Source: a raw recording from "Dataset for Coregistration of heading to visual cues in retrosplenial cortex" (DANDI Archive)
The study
The authors image calcium activity in retrosplenial cortex of awake, head-fixed mice inside an air-floated circular chamber with visual cues on its wall. A motor turns the chamber and the mouse walks along with the floor, so its heading relative to the cues changed while its head stays still. The study asks how this region aligns the sense of heading with visual landmarks.

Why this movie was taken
It is one recording of many, from a session where the wall cues were swapped between recordings; it was not chosen for what it shows. Male mouse SKKS088; excitatory neurons (Slc17a7-Cre) express GCaMP6s, which brightens when a neuron fires. One two-photon fluorescence panel of cell bodies and neuropil; 2.18 µm per pixel. Excerpt of 53.7 s, 180 frames, about 0.3 s apart (3 raw frames averaged, binned 2x2, lightly smoothed, fixed contrast; no motion or bleaching correction). Chamber still 0 to 3.8 s, then turning at about 21 degrees/s to the end; back at the starting heading (-129 degrees) at 21.2 and 38.4 s. Lighting and which cues were present are not recorded. The picture may be rotated or mirrored.

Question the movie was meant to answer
Does activity in these cells change when the chamber turns, and does it relate to the mouse's heading across repeated turns?

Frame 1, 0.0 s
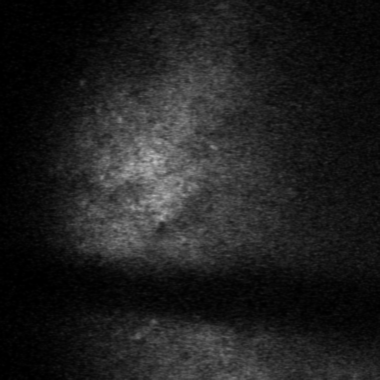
Excitatory neurons of the retrosplenial cortex are at rest or nearly so here, in a mouse whose chamber is still stationary. These cells lie along the midline, so the broad dark band is probably the superior sagittal sinus, whose blood absorbs light and carries no indicator, with cortex of the two hemispheres on either side. The smaller dark notch in the larger bank is probably a vessel too.

GCaMP6s fills the neurons' cytoplasm and brightens when spikes let calcium in; it rises over a few hundred milliseconds and fades over a second or more, so it reports bursts better than single spikes. Most of the glow is a diffuse felt of dendrites and axons, and only a few compact spots, one or two in each bank, stand out as possible active somata or processes. One frame cannot separate firing from high resting indicator, and the uneven glow may reflect expression or optical access.

In other work, retrosplenial cortex receives visual input and head-direction signals from the anterior thalamus, and some of its cells fire at preferred headings. Rotation will sweep the cues past the mouse while its head stays fixed, largely removing vestibular turning signals. A heading-related cell should brighten at the same heading on each lap.

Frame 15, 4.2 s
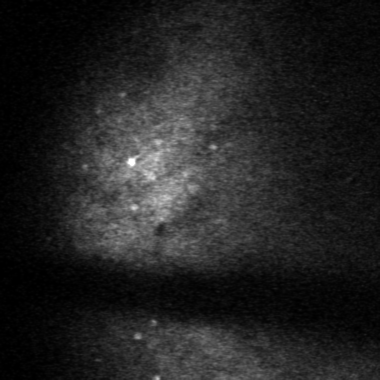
One excitatory neuron in the larger bank begins firing while the chamber is still stationary. Its soma is indistinct at 0.6 s, visible by 1.5 s and intense from 2.1 s through 4.2 s. GCaMP6s decays slowly, but a plateau of about two seconds suggests repeated spiking rather than one brief burst. Rotation cannot have triggered it. The cell may favour the starting heading, or follow arousal, movement or internal state; its behaviour at 21.2 and 38.4 s will help separate these.

By 4.2 s, about 0.4 s after turning starts, several other somata brighten: one nearer the midline in the same bank, one at the edge of the opposite bank, and some fainter ones. Heading has changed by less than 10 degrees, so motion onset, visual flow, walking or arousal probably explains this better than heading tuning. The vessel notch hardly shifts sideways, although a small change in focal depth remains possible.

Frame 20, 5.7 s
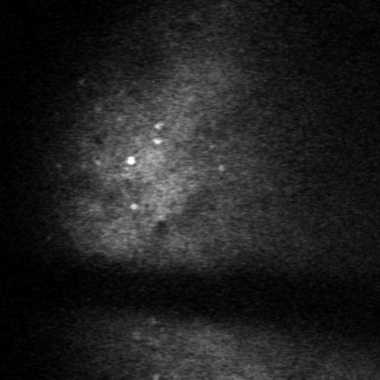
The active group is changing as the chamber sweeps through about 40 degrees. Two neighbouring somata farther from the midline than the persistently bright cell come on in turn: one, already faint at 4.2 s, sharpens by 5.1 s, the other by 5.4 s, and both are bright at 5.7 s. Meanwhile a soma elsewhere in that bank fades as another appears near it, and the pair at the edge of the opposite bank dims. Some cells thus rise while others fall, which a uniform arousal signal would not explain. A sequence of heading or cue responses would, but so would onset responses decaying while slower cells build up, and a slight focal shift may contribute to the dimming.

The first neuron stays intense, probably through continued spiking, though its near-saturated signal could hide changes. Broad tuning or a sustained internal state remains possible. Matching headings return near 23 and 40 s.

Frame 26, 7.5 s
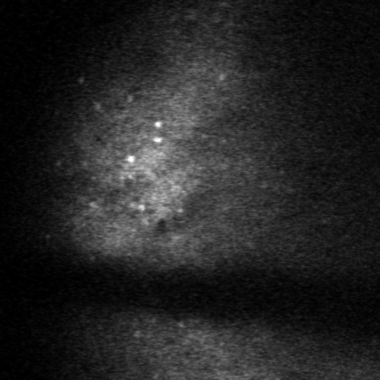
The active group keeps turning over as the chamber sweeps from about 40 to 80 degrees past its start. The soma nearer the midline fades through 6.6 s and is nearly gone by 6.9 s; by 7.2 s a distinct neighbour lights up beside it. A separate cell farther along the same bank also fades, while several faint somata emerge there by 7.5 s. Such a handover would fit cells tuned to different headings or cues, but the tissue also shifts slightly around 6.6 to 7.2 s, so a change in focal depth could hide some cells and reveal others.

The neighbouring pair stays active, and its outer member brightens further by 7.5 s, making a brief onset response less likely for these two. The first neuron dims somewhat but remains bright across roughly 80 degrees, so narrow heading tuning looks unlikely for it, with broad tuning or internal state still open. The present heading returns near 25 and 42 s.

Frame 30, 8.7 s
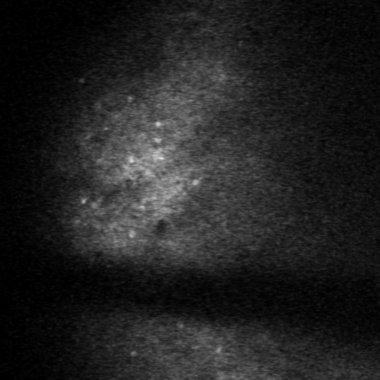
The three most active neurons are losing their calcium signal together as the chamber sweeps from about 80 to 100 degrees past its start. The first neuron and the neighbouring pair are still bright at 7.8 s, then dim through 8.1 and 8.4 s and are faint by 8.7 s. This gradual fall fits GCaMP6s decaying after spiking drops, so their firing probably eased around 7.8 s or earlier. Leaving a preferred range of headings could do this, as could a shared drop in arousal or drive.

Other cells rise meanwhile: one at the lateral fringe of the active area by 8.1 s, one near the midline and two in the opposite hemisphere by 8.4 s, and one beyond the vessel by 8.7 s. Both hemispheres therefore take part in the turnover. Some faint somata and the vessel stay recognisable, which argues against a large loss of focus, though a small depth change could contribute. Matching headings return near 26 and 43 s.

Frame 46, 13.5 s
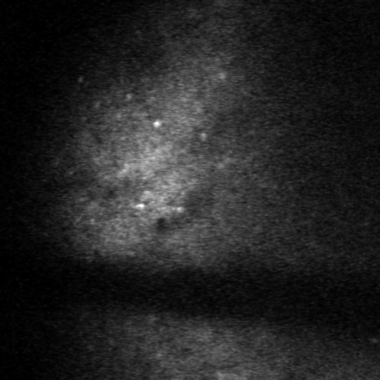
The active group shrinks to one dominant neuron and then recruits others as the chamber sweeps from about 97 to 196 degrees past its start. The neighbouring pair that had just dimmed fires again: its outer soma dips to about half strength by 9.0 s and is back at full strength by 9.6 s, alongside a soma at the inner fringe and one more lateral. The pair's inner soma fades by 11 to 12 s, while the outer stays intense to 13.5 s, probably through repeated spiking. Lit since about 28 degrees with only that one dip, the outer cell has now been active across nearly 170 degrees, so very broad tuning or a lasting internal state fits it better than a narrow heading response.

The opposite hemisphere's two active cells also fade, leaving few bright somata from 11.1 to 12.6 s. The vessel and the persistent soma stay distinct, so loss of focus alone is unlikely.

By 13.5 s two somata near the vessel are bright. One was active from 7.2 s to about 10 s, so it has fired again, against a single narrow preferred heading. The tissue shifts slightly at 13.5 s, so depth may contribute. This heading returns near 31 and 48 s.

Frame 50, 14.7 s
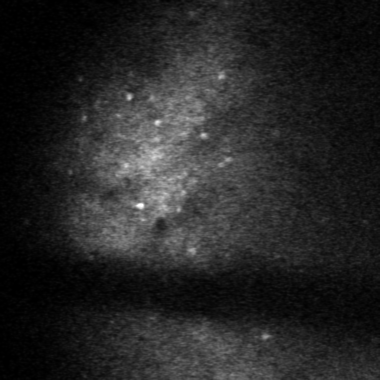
A broader set of neurons joins in as the chamber sweeps from about 200 to 227 degrees past its start, ending the sparse phase. Far from the midline, one soma sharpens at 13.8 s and stays bright to 14.7 s. Another farther along the bank strengthens over the same time, and two adjoining spots come on in turn, at 13.8 and 14.1 s. A soma beside the sinus appears by 14.1 s and one in the opposite hemisphere by 14.4 s, so both hemispheres are recruited again.

The long-active soma dims, probably as its spiking eases and calcium clears. Of the two cells near the vessel, one stays intense while its partner fades. These opposite changes argue against uniform arousal or a simple loss of focus, although a slight depth change could still reveal some cells. The staggered onsets fit heading or cue responses, but also behavioural drive on a single pass. Matching headings return near 31 to 32 s and 48 to 49 s.

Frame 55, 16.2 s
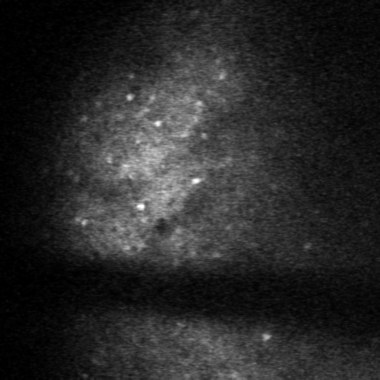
One neuron at the inner fringe of the active bank fires again as the chamber sweeps from about 221 to 253 degrees past its start. Its soma is indistinct at 15.6 s, clear at 15.9 s and among the brightest by 16.2 s. A rise this steep suggests a burst of spikes. A soma at this site, to within about 2 to 3 µm, was also lit around 9 to 10 s, near 100 to 130 degrees, so if it is the same cell it does not have one narrow preferred heading. A fainter soma at the edge of the same bank also emerges over these frames.

Other cells drop out: the soma beside the sinus by 15.6 s, the two adjoining spots and one nearby soma more gradually. A neighbour of that soma is lit only around 15.0 to 15.3 s, and others farther along come up by 15.6 to 15.9 s. The intense cell near the vessel and one far from the midline persist, while the opposite hemisphere's cell brightens to 15.9 s.

This mix of brief and sustained activity fits different tuning widths or behavioural drive, though a slight tissue shift at 16.2 s could affect the faint cells. The new onset heading returns near 33 and 50 s.

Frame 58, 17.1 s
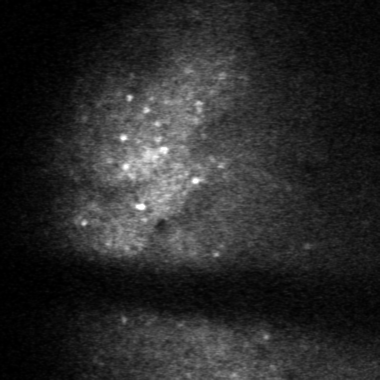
A cluster of neurons in the middle of the larger bank is recruited as the chamber sweeps from about 257 to 277 degrees past its start. One soma farther from the midline begins to emerge at 16.5 s and sharpens by 16.8 s. Two more appear at 16.8 s, where nothing distinct stood before, and one beside them becomes compact and bright by 17.1 s. Near-simultaneous onsets suggest shared drive, perhaps from a cue or heading, or from a behavioural change.

The previously active soma among them fades over the same frames, probably as its spiking eases. The inner-fringe neuron stays bright after its steep onset, so it has probably kept firing, and the cell near the vessel remains intense. In the opposite hemisphere, one soma appears by 16.8 s while the established one dims.

The vessel notch changes shape around 16.8 s, so a small depth change may have revealed some cells. This heading returns near 34 and 51 s.

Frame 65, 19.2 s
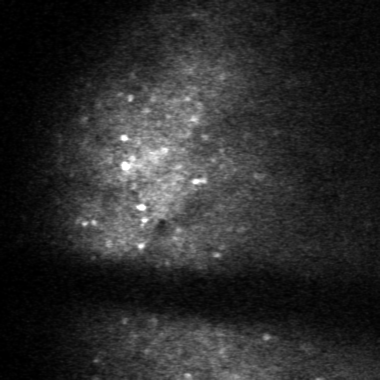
The mid-bank cluster splits as the chamber sweeps from about 272 to 316 degrees past its start, some members firing briefly and others holding. The cluster's brightest soma peaks around 17.4 to 18.0 s and dims through 18.6 to 19.2 s, and the member farther from the midline that came on first weakens too, consistent with a short burst followed by calcium clearance. Two others recruited with them stay lit: one reaches near saturation within a second, and another builds from 17.1 s to near saturation by 18.6 s, both probably through continued spiking. A common onset drive may have started the group, but it did not stop it together.

Two more cells come on toward the end: one at the sinus edge, faint at 18.6 s and bright by 18.9 s, and one beside the vessel, weak earlier and strong by 19.2 s. The intense cell near the vessel and the inner-fringe neuron both persist, the former now across roughly 120 degrees, so any heading tuning there is broad.

The neuropil has brightened by about a third since the sparse phase, in both hemispheres, which points to rising input across the region as well as firing in particular cells. The vessel notch stays nearly constant, making focal shift a weaker explanation here. These headings return from about 34 to 36.5 s.

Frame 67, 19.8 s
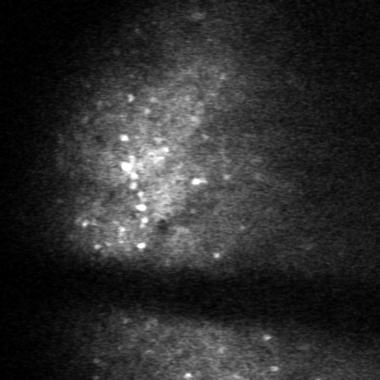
A row of neurons in the larger bank is recruited as the chamber sweeps from about 316 to 330 degrees past its start. The row lies between the near-saturated soma and the intense cell near the vessel. One soma, barely visible at 19.2 s, is distinct by 19.5 s and brighter by 19.8 s; a second is faint at 19.5 s and sharp by 19.8 s, and a third stands out only at 19.8 s. Staggered onsets in neighbouring cells suggest shared input, perhaps from a cue or heading, with behavioural drive still possible.

The neuropil peaks at the same moment, at about one and a half times its starting level, and it is raised in the opposite hemisphere too. Because neuropil pools many dendrites and axons, this rise favours a brain-wide increase in drive, as arousal or walking could give, over input confined to the row.

Two somata nearer the sinus and one in the opposite hemisphere also emerge at 19.8 s. Meanwhile one of two adjacent laterally placed cells fades and its partner stays lit, so the change is not uniform. The vessel notch softens slightly at 19.8 s, so a depth shift may have revealed the newest cells. This heading returns near 37 s.

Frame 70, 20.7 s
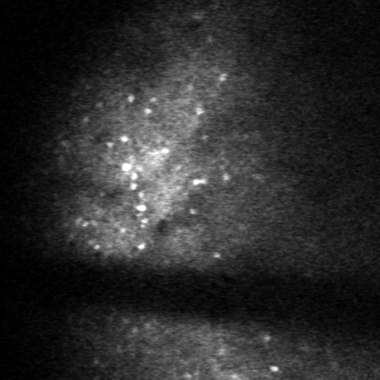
The row of neurons recruited at the end of the last interval keeps its calcium signal as the chamber sweeps from about 330 to 350 degrees past its start. Three of its somata stay distinct in every frame, which makes a momentary depth shift a weaker explanation for their appearance and favours real spiking, probably sustained.

Recruitment now spreads farther from the midline: one soma there becomes distinct at 20.4 s and brighter by 20.7 s, and two others brighten at 20.7 s. A small soma beyond the vessel also builds gradually. Beside the inner-fringe neuron, which holds near its maximum, an adjoining spot weakens to 20.4 s and then strengthens by 20.7 s; it could be a second cell or a process.

In the opposite hemisphere one soma fades steadily while another brightens from 20.1 s and stays lit. Such opposite changes again argue against uniform arousal as the only cause. The starting heading returns within half a second, giving the first lap-to-lap comparison; these headings recur near 37 to 38 s.

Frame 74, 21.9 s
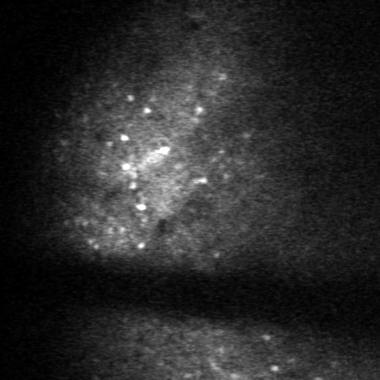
The neurons pass through their starting heading at about 21.2 s with about 30 somata bright, against about four when the chamber stood still, so heading alone does not set the population's activity. Movement, visual flow or arousal probably adds drive, and slow GCaMP6s decay carries over some signal from earlier headings. The soma nearer the midline that came on with the first turn stays dark here, so its early response was not simply to this heading.

One mid-bank soma climbs to near saturation by 21.0 s and holds through 21.9 s, probably through renewed or stronger spiking. A streak beside it also sharpens and could be a dendrite or bright neuropil. A soma farther from the midline brightens from 21.0 to 21.6 s, then eases. Meanwhile part of the recently recruited row fades, as do a small cell beyond the vessel and one at the sinus edge. At the inner fringe, the neuron that has led since 16 s loses about half its signal while the adjoining spot climbs to take its place. Opposite changes side by side make the spot a separate cell more likely than a process of its neighbour.

A thin curved process stands out in the opposite hemisphere at 21.9 s, but the vessel notch also changes, so a depth shift may have revealed it. This heading returns near 38 to 39 s.

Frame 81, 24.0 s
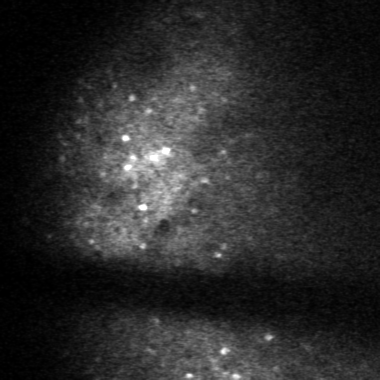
The neurons change part of their active set as the chamber sweeps from about 15 to 60 degrees past its start on the second lap. The streak beside the near-saturated mid-bank cell condenses by 22.5 s into a compact bright body by 22.8 s. It is therefore probably a second soma rather than only a dendrite or neuropil, firing while its neighbour stays bright. Another soma nearby becomes distinct by 23.4 s.

In the opposite hemisphere, one soma turns from faint to intense between 22.8 and 23.4 s and two others brighten, while a previously bright one fades. Near the sinus, two somata build from 22.8 s. Several cells farther from the midline dim by 24.0 s, as does the inner-fringe neuron, probably as spiking eases and calcium clears.

The intense cell near the vessel has now stayed bright across roughly 220 degrees, so sustained drive or internal state explains it better than heading tuning. Slight tissue movement may affect the fainter changes. The new onsets can be tested near 40 to 41 s.

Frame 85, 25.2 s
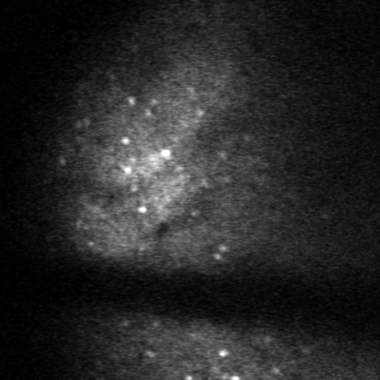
Several neurons lose calcium signal as the chamber sweeps from about 60 to 85 degrees past its start, and few new ones replace them. The second body beside the near-saturated mid-bank cell loses its compact outline from 24.6 s and is only diffuse glow by 25.2 s, while its neighbour stays intense. A smaller soma close by also dims, as do one at the sinus edge and one across the midline, whose companion there holds. Spiking in the dimming cells has probably eased, leaving GCaMP6s to decay.

Recruitment is modest: one soma near the sinus strengthens beside its partner, and one farther out sharpens by 24.9 s. Another in mid-bank brightens at 24.3 s, then eases.

The vessel notch narrows and then lengthens while the tissue shifts slightly, so a depth change may account for part of the dimming and makes the second body's identity as a soma less certain. The long-active cell near the vessel persists, which favours sustained drive. These headings return near 41 to 43 s.

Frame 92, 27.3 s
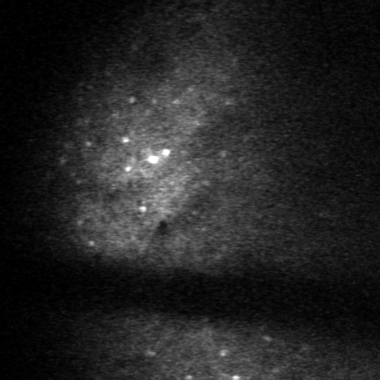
One mid-bank neuron fires strongly again as the chamber sweeps from about 85 to 128 degrees past its start. The second body beside the near-saturated cell is only diffuse glow through 25.8 s, then is compact and intense by 26.4 s and remains so to 27.3 s, shrinking slightly. A rise within 0.6 s suggests a burst of spikes. Its return at the same site, with its neighbour lit throughout, strengthens its reading as a separate soma. Having been active near 35 to 60 degrees and again from about 110, it does not fit a single narrow preferred heading; local input or behavioural drive could explain the repeat.

Most other changes are losses: both somata near the sinus fade, the brightest cell across the midline dims, and the long-active cell near the vessel weakens by 27.3 s, probably as spiking eases. A small soma at the lateral fringe emerges by 26.4 s. The vessel notch becomes more compact, so depth may contribute to the fading. The renewed firing can be tested near 43 to 44 s.

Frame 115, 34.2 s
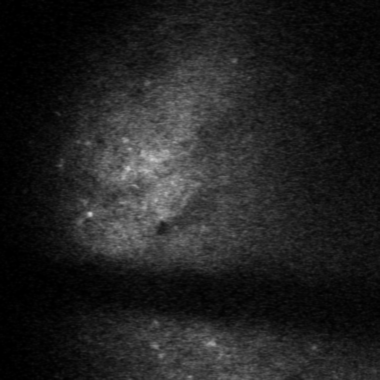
The larger bank loses most of its strong calcium signal as the chamber sweeps from about 128 to 272 degrees past its start. The mid-bank pair stays bright to about 31 s, then fades into diffuse glow by 33.0 s, probably as spiking stops and calcium clears. The long-active cell near the vessel is faint by 29.7 s and lost by 30.6 s. It was intense at this heading near 13.5 s, so its absence on the second lap strengthens internal state or behavioural drive over heading. The neuropil has also returned almost to its starting level, so the broad rise that began near 14 s is over.

Recruitment is sparse but draws on cells that were dark on the first lap: a soma beyond the vessel from 30.3 s, one far from the midline and one at the fringe of the bank by 31.8 s, and one between that fringe cell and the vessel, which pulses near 32.1 to 33.0 s. Most fade by 34.2 s while the fringe cell stays lit, and one across the midline brightens by 32.4 to 33.0 s. Renewed firing after about 200 degrees loosely echoes the first lap in timing, but not in its cells, and the mid-bank cluster seen near 17 s does not return at comparable strength. The vessel remains visible, making bleaching or lost focus alone unlikely, though a small depth change could contribute.

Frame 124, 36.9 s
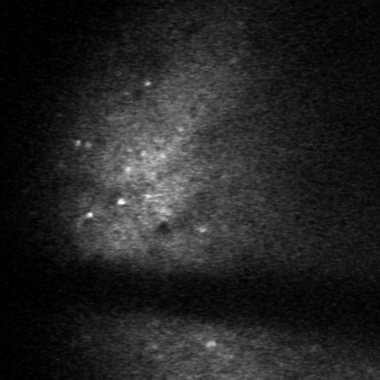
Strong firing returns to the larger bank as the chamber sweeps from about 272 to 330 degrees past its start, but in neurons that were dark at this heading on the first lap. One soma between the fringe cell and the vessel, which had pulsed near 32 to 33 s, brightens again from 34.5 s, is near saturation by 36.0 s and is still bright at 36.9 s, probably through continued spiking. Its site showed no signal on the first lap, and the cell that built from 17.1 to 18.6 s lies about 70 µm away, so this is a different neuron rather than a repeated heading response. A soma just beyond the vessel also returns, clear at 35.1 s, weaker at 36.0 s and bright again by 36.6 s; it too was dark on the first lap, and the cell that came on beside the vessel at 19.2 s is over 100 µm from it.

The same headings and cues therefore meet a largely different active group one lap later, and a smaller one, which fits a changing internal or behavioural state better than stable heading tuning. Cells tuned only under some conditions remain possible.

A mid-bank soma flashes at 35.4 s and decays by 36.6 s, as after a brief burst, while cells farther from the midline build more slowly. Across the midline, one soma persists as its smaller neighbours fade, so uniform arousal cannot explain everything.

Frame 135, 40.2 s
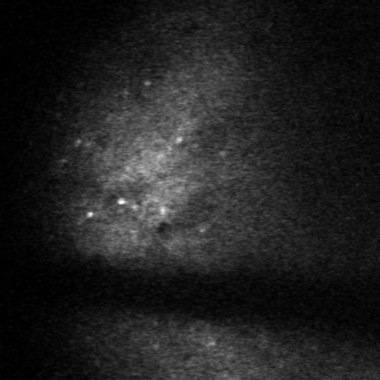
Neurons in the larger bank hand activity over again as the chamber passes its starting heading at 38.4 s and sweeps to about 38 degrees beyond. The soma beyond the vessel is brightest near 37.5 s, then fades to faint by 40.2 s. The small cell that built before the starting heading one lap earlier lies about 40 µm away, so this is not the same neuron answering again.

The near-saturated soma dims through 37.8 to 38.4 s, then brightens sharply by 39.0 s, probably with renewed spiking. Its fringe neighbour stays bright during the dip, which argues against simple loss of focus. One unbroken heading response fits this soma less well.

A soma nearer the midline comes on modestly at 38.1 s and flickers to 40.2 s. It sits where one lit just after the first turn began, at the same headings, yet that site stayed dark at 21 to 23 s, so a match on two of three passes hints at heading or cue input without establishing it.

A cell beside the vessel strengthens from 38.1 s, and two adjoining mid-bank somata emerge by 39.0 s, one fading by 40.2 s. They lie 40 µm or more from the previous lap's bright pair, so they are other cells. Vessel outline changes leave some depth effect possible. Across the midline, the persistent soma fades after 39.0 s.

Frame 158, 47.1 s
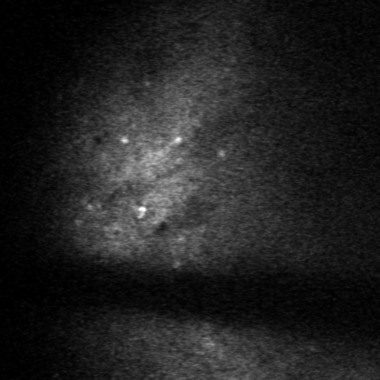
Two of the larger bank's brightest neurons fall nearly silent while a smaller group takes over, as the chamber sweeps from about 38 to 182 degrees past its start. The near-saturated soma and its fringe neighbour dim from 41.4 s, are faint by about 43 s, and probably stop spiking and clear their calcium. On the second lap about two dozen somata stayed lit through these headings, so the loss reflects which cells were active rather than a heading at which the region always falls quiet.

A mid-bank soma and one near the vessel emerge by 43.8 s. Both occupy, to within a couple of micrometres, the sites of cells that were intense for many seconds on the first and second laps, so they are probably the same neurons firing again. The one near the vessel brightens through 47.1 s and shows a curved extension that may be a process or second cell. At this heading on the second lap it was weakening, so heading alone does not set its firing. The other was intense from 17 s to about 27 s and comes on now at a heading some 150 degrees earlier than its first onset.

Another mid-bank soma dips at 43.2 to 43.8 s and recovers by 44.1 s, possibly through tissue motion. Across the midline, one soma brightens again by 41.4 s, then fades by 43.8 s.

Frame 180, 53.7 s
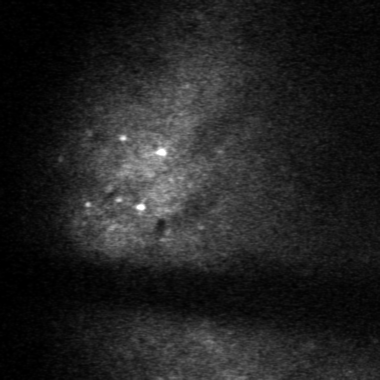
A mid-bank neuron starts firing strongly as the chamber sweeps from about 182 to 317 degrees past its start. Its soma is not distinct at 49.2 s, is near saturation by 50.4 s and stays so to 53.7 s, probably through repeated spiking. It sits about 6 µm from the soma that led the first lap's mid-bank cluster, a small but steady offset, so it may be that cell seen at a slightly different depth or a close neighbour. Its onset, near 230 to 240 degrees, comes some 25 to 30 degrees before that one's, and on the second lap the signal there was fading at these headings, so heading tuning is not established. The nearby soma lit until 49.2 s fades by 50.4 s, as does one at the sinus edge.

The cell near the vessel dims by 51.6 s and is intense at 53.7 s without its curved extension, so the two may be separate cells. A fringe soma dips alongside it, and the vessel outline changes, so depth may contribute.

Between them the soma that neared saturation on the previous lap returns at the same site: it rises at 51.9 to 52.5 s, near 280 to 290 degrees, and eases slightly by 53.7 s. Its main rise on the second lap began within about 10 degrees of this heading, which makes it the best heading or cue candidate, but its site was dark throughout the first lap. Across the midline, one soma brightens by 50.4 s and fades by 51.6 s.

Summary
Excitatory neurons of retrosplenial cortex, on both sides of a dark band that is probably the midline sinus, report their spiking through GCaMP6s, which rises quickly and fades over a second or more. In other work this region combines visual input with head-direction signals from the anterior thalamus (PMC10932540). Few neurons are distinct at 0.0 s; one fires from about 1.5 s, before turning starts at 3.8 s. Several others brighten by 4.2 s, and the active set then keeps changing, with some cells firing briefly and others for many seconds. After a sparse phase near 11 to 13 s, recruitment grows to its broadest near 19.8 to 22.5 s, when over 30 somata are bright and the neuropil of both hemispheres reaches about one and a half times its starting level. A mid-bank pair then dominates before most strong signals fade by about 33 s; strong firing returns by 36 s in mostly different cells. The third lap engages a smaller set, and about ten somata are bright at the end. A shared rise in drive probably explains part of this, but some cells fall as others rise, so uniform arousal cannot explain it all.

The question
The movie answers this partly. Activity changes around turning onset (4.2 s) and throughout rotation, but one neuron fired beforehand, the still baseline is under 4 s, and visual flow, walking, arousal and slight depth shifts are not separated. It gives no evidence that heading organises the population. Across about 110 active somata, the pattern at a heading is no more like the pattern at that heading one lap later than like patterns at other headings; similarity is high over 1 to 3 s and nearly gone by about 13 s, so the active set mainly drifts with time. The cell near the vessel is intense at about 200, 310 and 330 degrees past the start (13.8, 53.4, 19.8 s) yet silent near 200 degrees on the second lap (30.6 s). A few sites match on two of three passes: one rises near 280 degrees on the second and third laps (34.8, 52.2 s) but is dark on the first, and one lights just after the starting heading at 4.2 and 38.1 s but not at 21 s. Fewer than three laps cannot establish or exclude tuning in such cells.

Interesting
1. One broad bout, from about 14 to 27 s, carries most of the recruitment and raises the neuropil in both hemispheres. It is not a steady decline across laps: at 60 degrees past the start about 4, 24 and 12 somata are bright on successive laps. A spell of walking or heightened arousal could cause it, though the tissue also shifts by a few micrometres as it begins, so depth may contribute. I am confident of the bout, not its cause. Motion-corrected recordings over many laps, with pupil and walking tracked, would test it.

2. Neighbouring somata in a row come on with staggered onsets at 19.2 to 19.8 s, as the neuropil peaks, suggesting shared input or local coupling. The co-activity is fairly clear, but it was strong only once and a chance alignment is possible. Correlation against distance, compared with shuffled cell positions, would test it, and volumetric imaging would check depth.

3. The cell near the vessel stays intense for many seconds, goes quiet by 30.6 s, and fires again at the same site from 43.8 s. This could signal a persistent internal state, or intermittent high excitability. I am fairly sure it is one cell, since its position holds to within about 2 µm. Tracking it through still, dark and turning periods alongside behaviour, with targeted electrical recording to confirm sustained spiking, would separate these.

